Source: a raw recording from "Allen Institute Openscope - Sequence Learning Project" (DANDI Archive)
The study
Head-fixed mice on a running wheel passively watch three 2 s natural movie clips (A, B, C) while two-photon microscopy images four visual cortical areas at two depths each. Training repeats A-B-C for 50 min, then shows random order for 20 min. The study asks whether cortical neurons come to predict a learned sequence.

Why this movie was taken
One of many recordings, not chosen for what it shows; it may be uneventful. Awake male mouse 684475, 102 days old, 56 min into a training session (none earlier on record), in the random-order part. Anteromedial visual cortex (AM), 275 µm deep; GCaMP6f in upper-layer excitatory neurons (Cux2-CreERT2;Camk2a-tTA;Ai93) brightens when a cell fires. Left: fluorescence, fixed contrast. Right: dF/F against each pixel's median in this clip, 0% (black) to +36% (white). Flickering speckle is noise. 142 frames, 0 to 59.26 s, about 0.42 s apart, each averaging 4 raw frames; motion-corrected by the authors, smoothed; 1.19 µm per pixel. Onsets (s): B -1.2, 0.8, 8.8, 10.8, 30.8, 44.9, 48.9; grey 2.8, 4.8, 12.8, 28.8, 34.8, 36.8, 50.9, 58.9; C 6.8, 14.8, 20.8, 22.8, 24.8, 32.8, 42.9, 46.9, 54.9; A 16.8, 18.8, 26.8, 38.8, 40.8, 52.9, 56.9. Running speed about 0 throughout.

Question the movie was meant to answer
Does fluorescence change anywhere in the field, where and when, and is any change related to the clips or grey screen?

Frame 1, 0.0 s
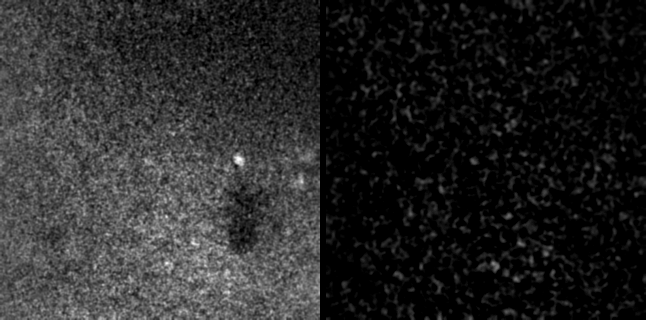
The excitatory neurons of layer 2/3 or its lower border in area AM are seen here about 1 s into clip B, while the mouse sits still. AM is a higher visual area; in other work it receives input from primary visual cortex and connects with parietal and cingulate areas, so its firing can reflect behaviour and context as well as the image. When a neuron spikes, voltage-gated channels admit calcium, which binds GCaMP6f and brightens it within a fraction of a second; the signal then decays over several hundred milliseconds, so brief firing should span only one or a few frames. After 50 min of A-B-C, random order now breaks any learned expectation, and a predictive network might respond to the surprise.

At this moment no cell is clearly active: the dF/F map holds only scattered speckle, with a slightly stronger patch that is too weak to call. Resting fluorescence is mostly a diffuse haze, probably neuropil (dendrites and axons) with few resolvable cell bodies, so weak or sparse spiking could go undetected. One compact bright spot, perhaps a strongly labelled soma or process, lies beside an elongated dark gap, probably a blood vessel, which contains no GCaMP and absorbs light.

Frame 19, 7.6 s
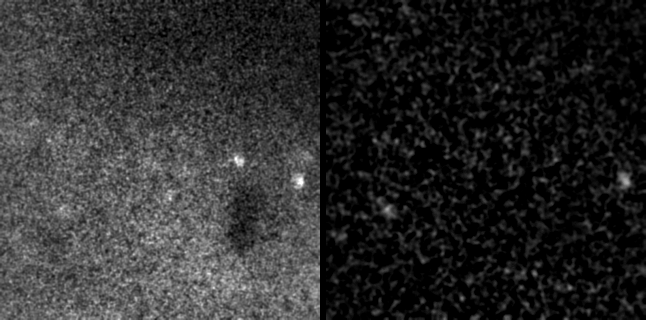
Individual layer 2/3 neurons in AM are firing sparsely and at different moments rather than as one population. The compact spot beside the vessel is brighter by 3.4 s, 0.6 s into grey, stays up at 3.8 s and is back to baseline by 4.6 to 5.0 s. A brief spike burst probably admitted calcium that was then pumped out. Its roughly soma-sized shape and this transient make it most likely an active cell body, not just a strongly labelled structure. A second patch about 20 µm away rises alongside it and peaks slightly later, at 4.2 s, probably a neighbouring neuron or a nearby branch.

Now, 0.8 s into C, a neuron near the field's edge is bright, along with a weaker, soma-sized spot on the opposite side. The edge neuron began to rise at 6.3 s and had reached two-thirds of its peak by 6.7 s, before C began; it peaked at 7.1 s. C may have boosted its firing but did not start it. The weaker spot rose only at 7.6 s, so it could be driven by C. Two fainter patches, one broad, appeared 0.5 s into the repeated B and were gone by 2.5 s; the compact one is probably weak firing of a cell near the vessel.

Single occurrences cannot separate responses to clips or grey from spontaneous firing, and locomotion is not the cause, since the mouse is still.

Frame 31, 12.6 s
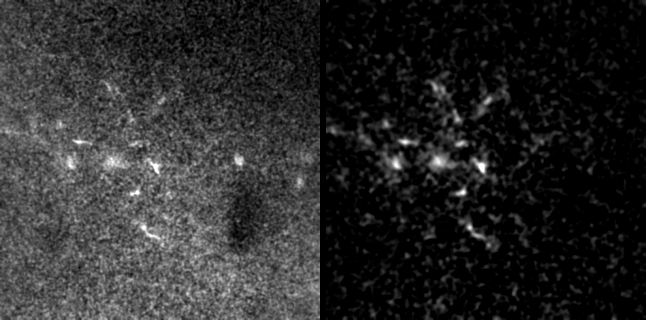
One neuron has probably just fired strongly enough to load much of its dendritic tree with calcium. At 12.6 s, thin segments light up around a soma-sized, blurred glow, some reaching well over 100 µm away. None is visible at 12.2 s, so the tree filled within about 0.4 s. This layout suggests the basal dendrites of a pyramidal cell whose soma is either still lightly loaded or slightly off focus. The segments look broken up probably because each branch crosses the thin imaging plane only in places. A burst of back-propagating spikes opening dendritic calcium channels would explain the joint brightening, although local dendritic spikes or several co-active cells remain possible.

The event falls 1.8 s into the second of two Bs, just before grey, so it is not a response to grey. A neighbouring soma-sized cell was already active at 10.9 s, only 0.1 s after this B began, probably too early for its onset to have started it. It has stayed active for nearly 2 s and is now brighter, well before the central tree filled, so it is a separate neuron. The edge neuron stayed active at 8.4 s, late in C, then returned to baseline by 8.8 s.

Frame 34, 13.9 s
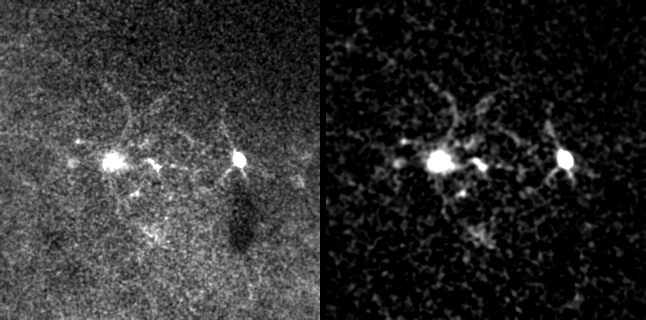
Three neurons now fire strongly, with overlapping but staggered bursts. The central cell's soma, only a glow at 12.6 s, brightens sharply by 13.0 s and stays bright, while its dendrites are strongest at 13.0 s and then dim by about a quarter. One branch now traces back to the soma, supporting a single pyramidal cell. Dendrites reaching most of their peak before the soma fits their small volume per membrane area, with continued spiking holding the soma up; dendritic spikes leading the somatic burst are also possible. The smaller neighbouring cell, active since 10.9 s, peaks together with the central soma at 13.0 to 13.4 s and has lost half its signal by 13.9 s, so the two may share input.

The cell beside the vessel begins to rise at 13.4 s, then strongly at 13.9 s, filling its soma and proximal dendrites, which confirms it is a neuron. Its rise starts about 0.6 s into grey, and its earlier burst also began about 0.6 s into grey after two B clips. That hints at a response to grey or to the end of B, but two events could be coincidence.

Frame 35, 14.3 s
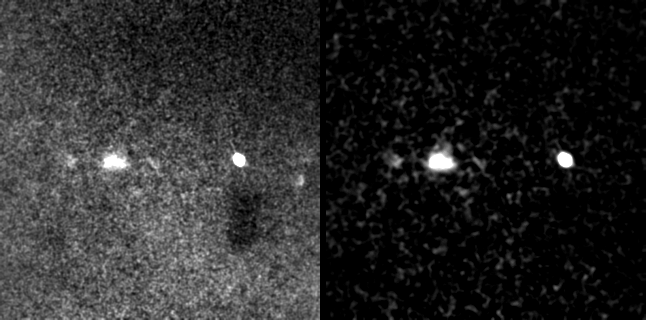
Dendritic calcium has apparently dropped in both strongly active neurons while their somata stay loaded. In 0.4 s the central cell's branches and its bright neighbouring segment fall to about a third, and the vessel cell's proximal dendrites, filled at 13.9 s, are almost gone. Thin processes have more membrane per volume, so pumps and exchangers clear them faster than a soma, and GCaMP6f itself can lose half its signal in 0.14 s in transgenic cortex (PMC4177405), so a pause in spiking could produce this within one frame. The remaining somatic glow is then slower calcium clearance, continued spiking, or both.

Clearance may not explain everything. The two trees dim together although their somata brightened at different times, and the central soma's outline flattens. A small focal shift could therefore have moved some branches out of the plane. Resting cells near the vessel keep their contrast, which argues against a large shift, but the drop still cannot be read as a clean decay rate.

Grey is still on, 1.5 s after its onset and 0.5 s before C, so C's onset did not cause the change.

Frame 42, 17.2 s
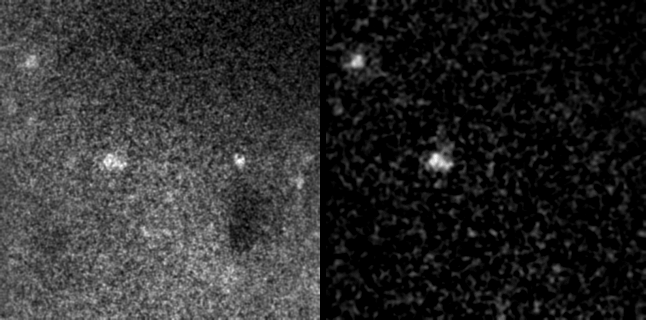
The central pyramidal cell probably fires again before its calcium finally clears. Its branches return at 14.7 s, just before C, and strengthen further at 15.1 s, to about two-thirds of their first peak, while the soma holds its plateau until 15.6 s. The vessel cell's soma dims slowly over the same frames, so this is not a shared burst. A focal shift back into plane could also re-expose branches. Because they were back before C, C did not start this, though it could have boosted it.

From 16.0 s no branches are visible and the central soma fades steadily but stays raised at 17.2 s, at about half its plateau, as expected when a large load is pumped out after firing stops or slows. The vessel cell is nearly at baseline by 16.0 s, and the smaller neighbour of the central cell cleared by 15.1 s.

A different, edge-lying soma-sized spot appears at 16.8 s, right at A's onset and too early to be driven by it. Another, clearer one appears at 17.2 s, 0.4 s into A. That timing fits a response to A, but one event cannot show it.

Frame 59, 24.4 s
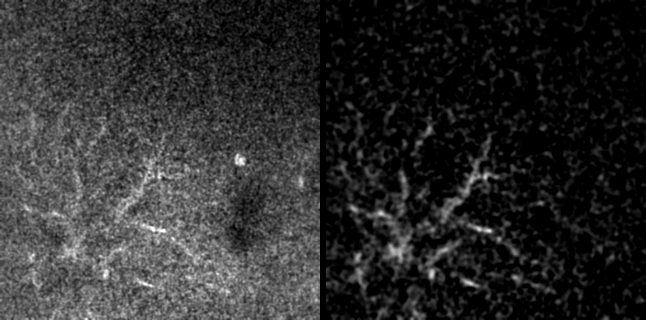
A neuron that had been silent has just fired a burst, loading a large dendritic tree with calcium. At 24.4 s, branches spanning well over 100 µm radiate around a blurred hub, and the tree is clearly not the central cell's. Only a trace shows at 24.0 s and none before, so the load built up within about 0.4 s. No crisp soma appears, so the cell body probably lies just out of plane; two co-active cells are also possible. Resting cells and the vessel look unchanged in this frame, so a focal shift is an unlikely cause of so many branches brightening at once.

This falls 1.6 s into the second of two Cs. Earlier C presentations produced no such arbor, so C alone does not reliably drive it.

Before that, the central soma cleared slowly, with a time constant near 2.5 s, nearing baseline at about 21 s. That is much slower than GCaMP6f decay after a brief burst, whose half-time is 0.14 to 0.35 s in mouse cortex (PMC4177405), and slower than the roughly 1 s fade of its smaller neighbour. The edge cell seen 0.4 s into A was gone by 18.5 s and is absent in the next A, weakening an A response. A different edge cell was active 0.5 to 1.0 s into that A and quiet by 21.0 s.

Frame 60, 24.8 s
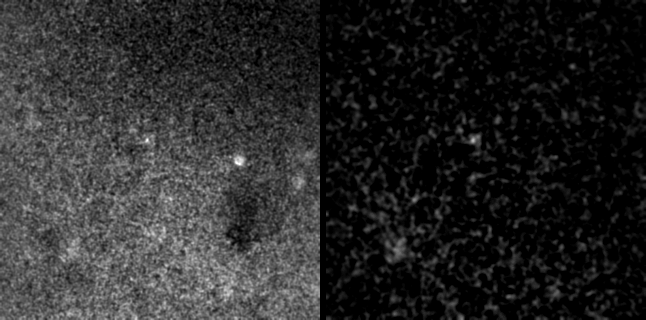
The neuron's burst is already over, and its dendrites are emptying. Within one 0.4 s frame the tree falls to about a quarter of its signal, leaving the blurred hub and a faint outline of the same branches. That rate fits GCaMP6f after a brief burst, since its half-decay is 0.14 to 0.35 s in mouse cortex (PMC4177405), helped by pumps and exchangers that clear thin branches quickly. The hub fades less than the thin branches, as expected for a larger, more slowly cleared cell body lying slightly out of plane.

A movement in depth is the main alternative, because dim resting branches briefly brought into focus would look like a rise. It is the weaker explanation: the cells beside the vessel keep their contrast in both frames, and a dimming remnant of the same tree remains. A small shift still cannot be excluded.

A soma-sized spot also appears near one former branch tip. It may be another neuron firing weakly.

The loss coincides with the start of another C, too early to be a response to it.

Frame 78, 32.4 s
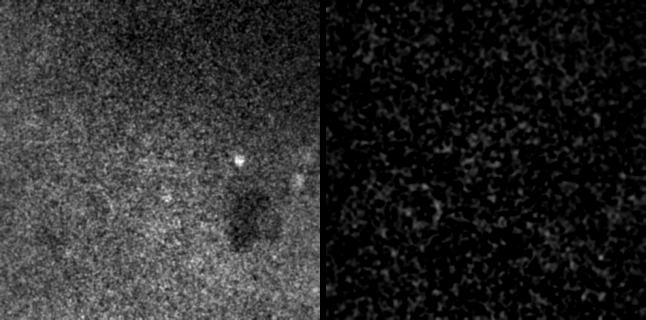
Layer 2/3 firing in AM is sparse again, with one brief active episode and then near silence. The hub left from the 24.4 s arbor is back at baseline by about 25.6 s, 0.8 s into C.

At 27.3 s, 0.5 s into A, two neighbouring spots near the edge of the field brighten, with weaker ones closer to the centre, including the small neighbour of the central cell. The first edge spot is the same cell that fired at 17.2 s, 0.4 s into an earlier A that also followed C. It was silent in the repeated A at 18.8 s, so this is a hint of tuning to A, or to A after C, from only two events. The second edge spot was already slightly raised at 25.6 and 26.5 s, during C, so A did not start it. By 28.6 s, with grey about to begin, all are back to baseline, as expected for a short burst followed by calcium extrusion and indicator decay.

The vessel cell stays at baseline 1.0 s into grey, which weakens a general grey response. This grey followed A, so a B-offset response remains possible. At 32.4 s, 1.6 s into B, a faint thin arc is too weak to call.

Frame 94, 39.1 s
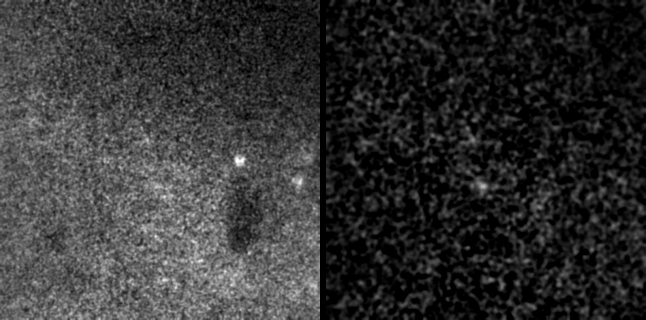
Layer 2/3 of AM is quiet through C and the first grey, then a few neurons fire weakly during the second grey, before A begins. A tiny spot brightens at 37.0 s, 0.2 s into that grey, and is fading at 37.4 s, as a brief event should; it is more likely a small process or out-of-plane cell than a focal change, though the neighbouring resting edge cell also looks slightly brighter. One soma-sized cell rises from 37.8 s and peaks at 38.7 s, and another beyond the vessel brightens at 38.2 s. All three precede A, so A did not start them.

At 39.1 s, 0.3 s into A after 4 s of grey, a soma-sized patch near the centre brightens for one frame, and dF/F rises by about 2% across much of the field. The vessel lumen and the dimmest tissue brighten too, and the field has been slightly brighter early in A than late in A throughout, by about the same amount in dim and bright tissue. That is the behaviour of screen light reaching the detector, and it makes a shared neuropil response a poor explanation, though a small one could be hidden beneath.

The vessel cell stays at baseline 0.8 s after B gives way to C, and again 0.9 s into grey after C. B's end alone therefore looks insufficient; only B followed by grey, or chance, still fits its bursts.

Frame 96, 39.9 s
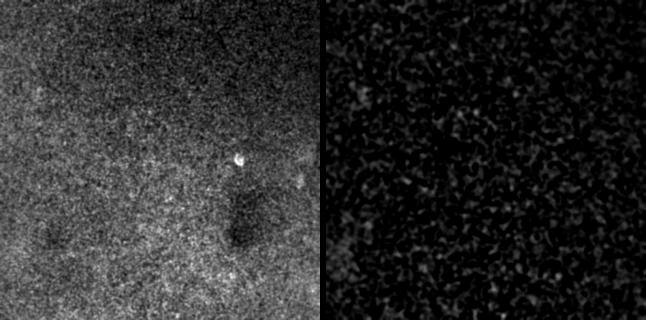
Firing in layer 2/3 stays weak and brief as A continues, shifting between cells rather than building across the population. The central patch is gone by 39.5 s, while a different soma-sized cell near the far edge, away from the vessel, brightens 0.7 s into A and is fading at 39.9 s. A few spikes, followed by calcium extrusion and GCaMP6f decay, would explain this. It is one of the two edge cells that brightened at 27.3 s, 0.5 s into another A, but it had been slightly raised before that A began, so its link to A is weak. The vessel and the resting cells beside it hold their contrast through these frames, so a focal shift is an unlikely cause of the rise or the fade. A faint broad patch near the same edge at 39.9 s is too weak to call.

The field-wide rise at 39.1 s shrinks with A still playing. It fits light from the screen, which varies as the clip plays, better than shared visual drive to neuropil.

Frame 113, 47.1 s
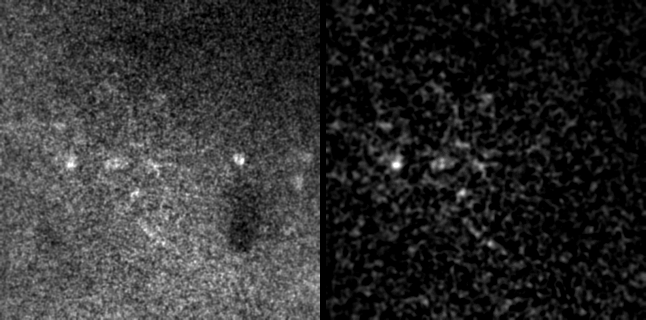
Layer 2/3 stays mostly quiet through the two As, then several neurons fire in turn around C and B, and the central pyramidal cell fires again. At 47.1 s, 0.2 s into C, a broader blurred patch and thin segments light up over about 150 µm. They retrace the soma and dendrites that filled at 12.6 s, so this is the same neuron. The compact soma-sized spot beside it is the same neighbour that was active then. The tree is absent at 46.7 s and the central soma rises only modestly, so a few back-propagating spikes probably filled the dendrites. This is about 2.2 s after B began, close to the 1.8 s of the first event, and so soon after C's onset that firing could have begun as B ended. The pair may share input.

Earlier, a different soma-sized cell brightened at 44.1 s, 1.2 s into C, and faded through the start of B. An elongated spot near the vessel then rose at 45.0 s, just as B began, peaked strongly at 45.4 s and was nearly gone by 45.8 s. It also lit up weakly 0.5 to 0.9 s into an earlier B, but not in the others, so a B response is only a hint. The resting cells and vessel are unchanged at 47.1 s. The vessel cell stayed at baseline.

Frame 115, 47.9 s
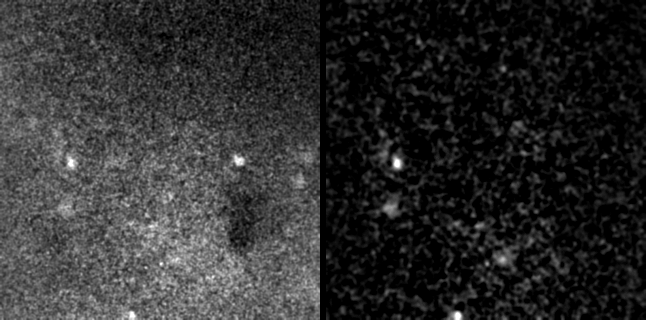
The central cell falls silent at once while its compact neighbour keeps firing, and other neurons join about 1 s into C. The compact cell peaks at 47.5 s, just as the central patch and its thin segments fall to near baseline, and stays bright at 47.9 s. That confirms two separate neurons, one of which is still spiking or clearing calcium.

The tree's loss within one frame fits GCaMP6f decay and fast extrusion from thin branches after a small load, and the branches stay dark at 47.9 s. Resting cells near the vessel keep their contrast, so a focal shift is not needed to explain it.

At 47.9 s, 1.0 s into C, a blurred patch beside the compact cell, another deeper in the field and a sharp spot at the field's edge brighten. The blurred ones are probably out-of-plane somata. The patch beside the compact cell is at the same place as the weak spot that rose 0.8 s into the first C at 7.6 s. That repeat fits a C response, but the intervening Cs did not evoke it, so spontaneous firing remains possible. The vessel cell shows no rise.

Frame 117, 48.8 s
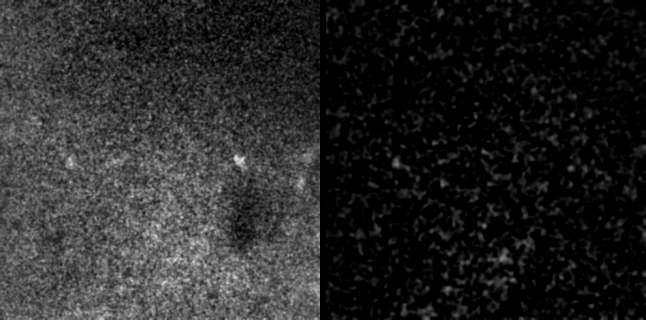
The active layer 2/3 neurons fall quiet together before C ends, with no new firing visible. The compact cell fades smoothly from its peak, with a time constant near 1.1 s, and keeps only a weak signal at 48.8 s. That fits a burst that has stopped, leaving calcium to be extruded and GCaMP6f to release what remains. The deeper blurred patch likewise fades to a trace.

The blurred patch beside the compact cell and the sharp edge spot drop within one frame to roughly a third or less of their signal, and a weak remnant of the edge spot may persist through 48.8 s. GCaMP6f can decay this fast after brief firing (half-time 0.14 to 0.35 s in mouse cortex, PMC4177405). The resting cells near the vessel do not lose contrast, so movement is not needed, but the edge spot lies at the very border of the field and stays less certain than the compact cell.

B begins only after this decline. If C drove any of this activity, the response was not sustained through the clip; spontaneous bursts fit equally well. The vessel cell remains at baseline.

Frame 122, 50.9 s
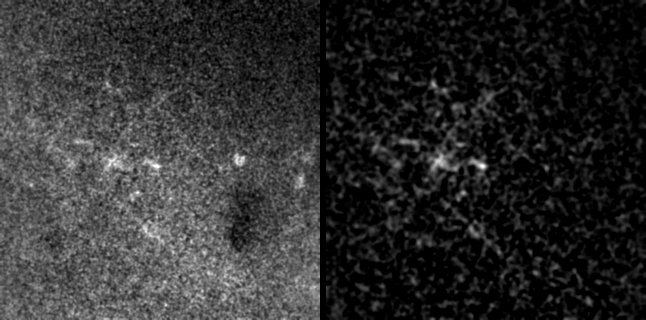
The central pyramidal neuron is firing again as B ends, loading its dendrites with calcium. The compact cell was near baseline by 49.2 s. A very faint rise in the central soma and branches from 49.6 to 50.4 s, during B, is barely above noise; at 50.9 s a blurred hub and thin segments spanning over 100 µm appear clearly. They lie where the same tree lit up at 12.6 and 47.1 s, including the bright segment beside the hub, so that segment is most likely one of this cell's dendrites. As at 12.6 s, branches show clearly while the soma is only a glow. Resting cells near the vessel are unchanged, so a focal shift is an unlikely cause.

The firing began at the latest as B gave way to grey, so grey probably did not start it. All three events in this one neuron came about 2 s after a B began (1.8, 2.2 and 2.0 s), and none in any other clip or in grey. That hints at a late-B response, but three of the six Bs that started in this minute drove nothing, so it is not reliable. The compact neighbour rises only slightly this time. The vessel cell shows no rise, but grey has only just begun.

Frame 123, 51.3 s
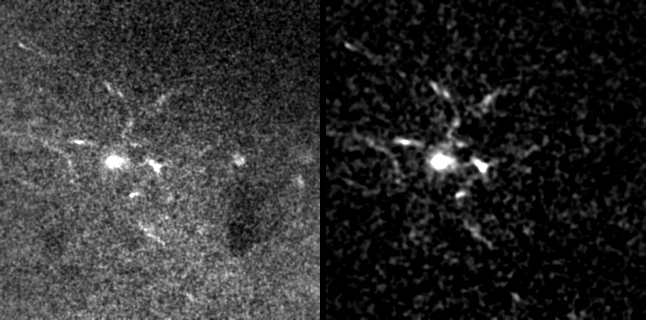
The central pyramidal neuron fires strongly as grey begins, and its burst is still building. The glow becomes an intensely bright soma within 0.4 s, while the branches around it brighten and extend well over 100 µm. Continued spikes probably open somatic calcium channels and back-propagate into the basal dendrites. The branches converge on this soma and match the tree filled at 13.0 s, segment by segment; the angular bright segment beside it has lit up with this cell each time, so it is a dendrite, perhaps a branch point, rather than a second cell.

The dendrites had reached about half their peak when the soma was little more than a third of the way, as at 12.6 s, consistent with thin processes loading faster. Resting cells near the vessel are unchanged, so focus does not explain the gain.

Grey probably did not start this burst, but could be prolonging it. The compact neighbour, which fired alongside the two earlier events, stays weak, so the two cells are not obligatorily coupled. The vessel cell shows no rise 0.4 s into grey, just before the delay of its previous bursts.

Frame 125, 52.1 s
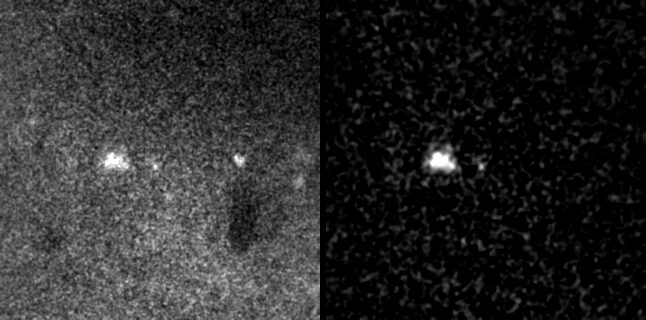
The central neuron has probably stopped or slowed its firing, so its dendrites are clearing calcium while its soma stays heavily loaded. The branches dim but remain traceable at 51.7 s, as the soma reaches its peak, and are nearly lost by 52.1 s. This stepwise fade over two frames fits extrusion through thin-branch membrane plus GCaMP6f decay. Resting cells near the vessel keep their contrast, so defocus is a weaker explanation, although the soma's outline turns irregular, as it did at 14.3 s when its dendrites dimmed, and some movement in depth cannot be excluded.

The bright segment beside the soma outlasts the thin branches, then shrinks to a dot while the soma stays bright, as a thicker dendrite of this cell should.

The vessel cell shows no dF/F rise 1.2 s into grey after B, past the 0.6 s delay at which both its earlier bursts began. B followed by grey is therefore not sufficient; those bursts each followed two B clips, or were chance.

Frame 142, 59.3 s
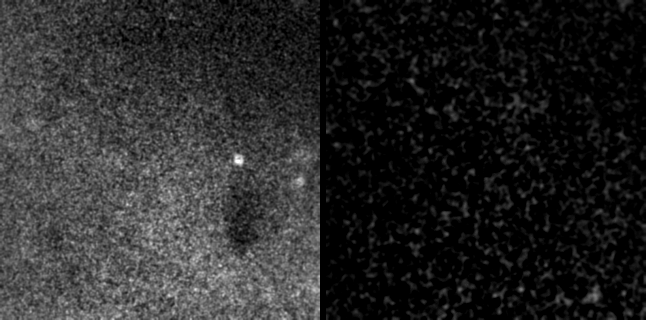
The central neuron recovers from its large calcium load over about 5 s, and the local population then falls nearly silent. Its soma fades steadily at 53.4 and 54.6 s, is barely above noise by 55.5 s and is gone by 58.0 s, while the bright dot beside it is lost by 52.5 s. The somatic time constant, about 2.2 s, nearly equals that after the same cell's first burst (about 2.5 s), although a different run of clips followed. The slow fade is therefore more likely a property of this cell, such as strong calcium buffering or slow extrusion from a large soma, than a chance tail of late spikes. Its compact neighbour cleared in about half the time. The fade continues through grey, A and C with no rebound, so neither clip visibly re-excited the cell.

Two other edge neurons are weakly active at 54.6 s, 1.7 s into A. Both are still raised 0.6 s into C and gone by 56.7 s, so C did not start them. A faint edge patch 0.4 s into the final grey is too weak to call.

Over this minute, a few neurons clearly fired in separate bursts, and some cells fired more than once, but none tracked a clip or grey reliably. With so few repeats, weak tuning or a response to broken sequence cannot be ruled out.

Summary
Layer 2/3 pyramidal neurons in AM integrate visual, behavioural and contextual input. When they spike, calcium enters the soma and dendrites and brightens GCaMP6f, then pumps and exchangers remove it. Over this minute, the still mouse's neurons fired sparsely, in separate bursts, and a few cells fired repeatedly. The cell beside the vessel fired from 3.4 s and again from 13.4 s. One central pyramidal neuron accounts for three events: it filled its dendrites at 12.6 s and recovered by about 21 s, lit up briefly at 47.1 s, and burst again around 50.9 s, peaking at 51.3 to 51.7 s, losing its dendritic signal by 52.5 s and its somatic signal by 58.0 s. A compact neighbour fired with the first two (10.9 to 14.3 s and 47.1 to 48.8 s) but barely with the third. Another neuron filled a large tree at 24.4 s that faded to a quarter within 0.4 s, a rate GCaMP6f allows after a brief burst. Weaker firing appeared in other cells, for example at 7.1, 17.2, 27.3, 38.2 and 45.4 s. Between bursts the field was almost silent, and no population-wide calcium response to clips or grey was found.

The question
The movie answers it partly. Fluorescence clearly changes in individual somata and dendrites: the vessel cell (3.4 to 4.2 s and 13.4 to 15.6 s), the central cell (12.6 to about 20 s, 47.1 s, 50.9 to 55.5 s), its compact neighbour, the 24.4 s arbor and a cell near the vessel (45.4 s). Resting cells and the vessel did not change measurably at these moments, so large focal shifts are unlikely, though small ones cannot be excluded. The whole field also varies by about 1 to 2% in step with the clips, brighter early in A and dimmer late in A. It does so equally in dim and bright tissue, and the same clip profile appears in other mice and in area PM, so it is most probably screen light, not calcium. The relation of single cells to stimuli stays unresolved. The central cell's three events all came 1.8 to 2.2 s after a B onset, but three other Bs evoked nothing. Single cells repeated once near A onset (17.2 and 27.3 s), near B onset (1.3 and 45.0 s) and about 0.9 s into C (7.6 and 47.9 s), each missing most presentations. Prediction or surprise cannot be judged from one minute without a sequence-order comparison.

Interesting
1. The vessel cell began to fire about 0.6 s into grey only after two consecutive Bs (3.4 and 13.4 s), the only two such runs here. It could signal release from a repeated image or a violated expectation. Confidence is low, as two events may be chance. Averaging this cell over all B-B-grey, single-B-grey and other repeat-grey runs would test it.

2. The central cell fired only around the end of B, in three of six Bs, twice together with its neighbour. Weak tuning to late B, shared input or slow spontaneous co-activity would all fit. Confidence is low. Averaging both cells over every B in the 20 min block, split by what came before and after, would decide.

3. Dendrites brightened before or more clearly than the soma (12.6, 50.9 s) in the same cell. Fast calcium loading of thin branches, or dendritic spikes preceding somatic firing, could explain this. Confidence is low to moderate because each frame averages 0.4 s. Fast volumetric imaging with a calcium-independent structural label, ideally with somatic recording, would separate these.

4. The central soma cleared with nearly the same time constant after both large bursts (about 2.5 and 2.2 s), while its neighbour took about 1 s and GCaMP6f half-decay is 0.14 to 0.35 s in mouse cortex (PMC4177405). The repeat suggests a property of this cell, such as strong buffering or high indicator expression, more than tapering spikes. I am confident of the slow fade, not its cause. Simultaneous electrical recording would decide, and comparing decays at different indicator levels would test buffering.

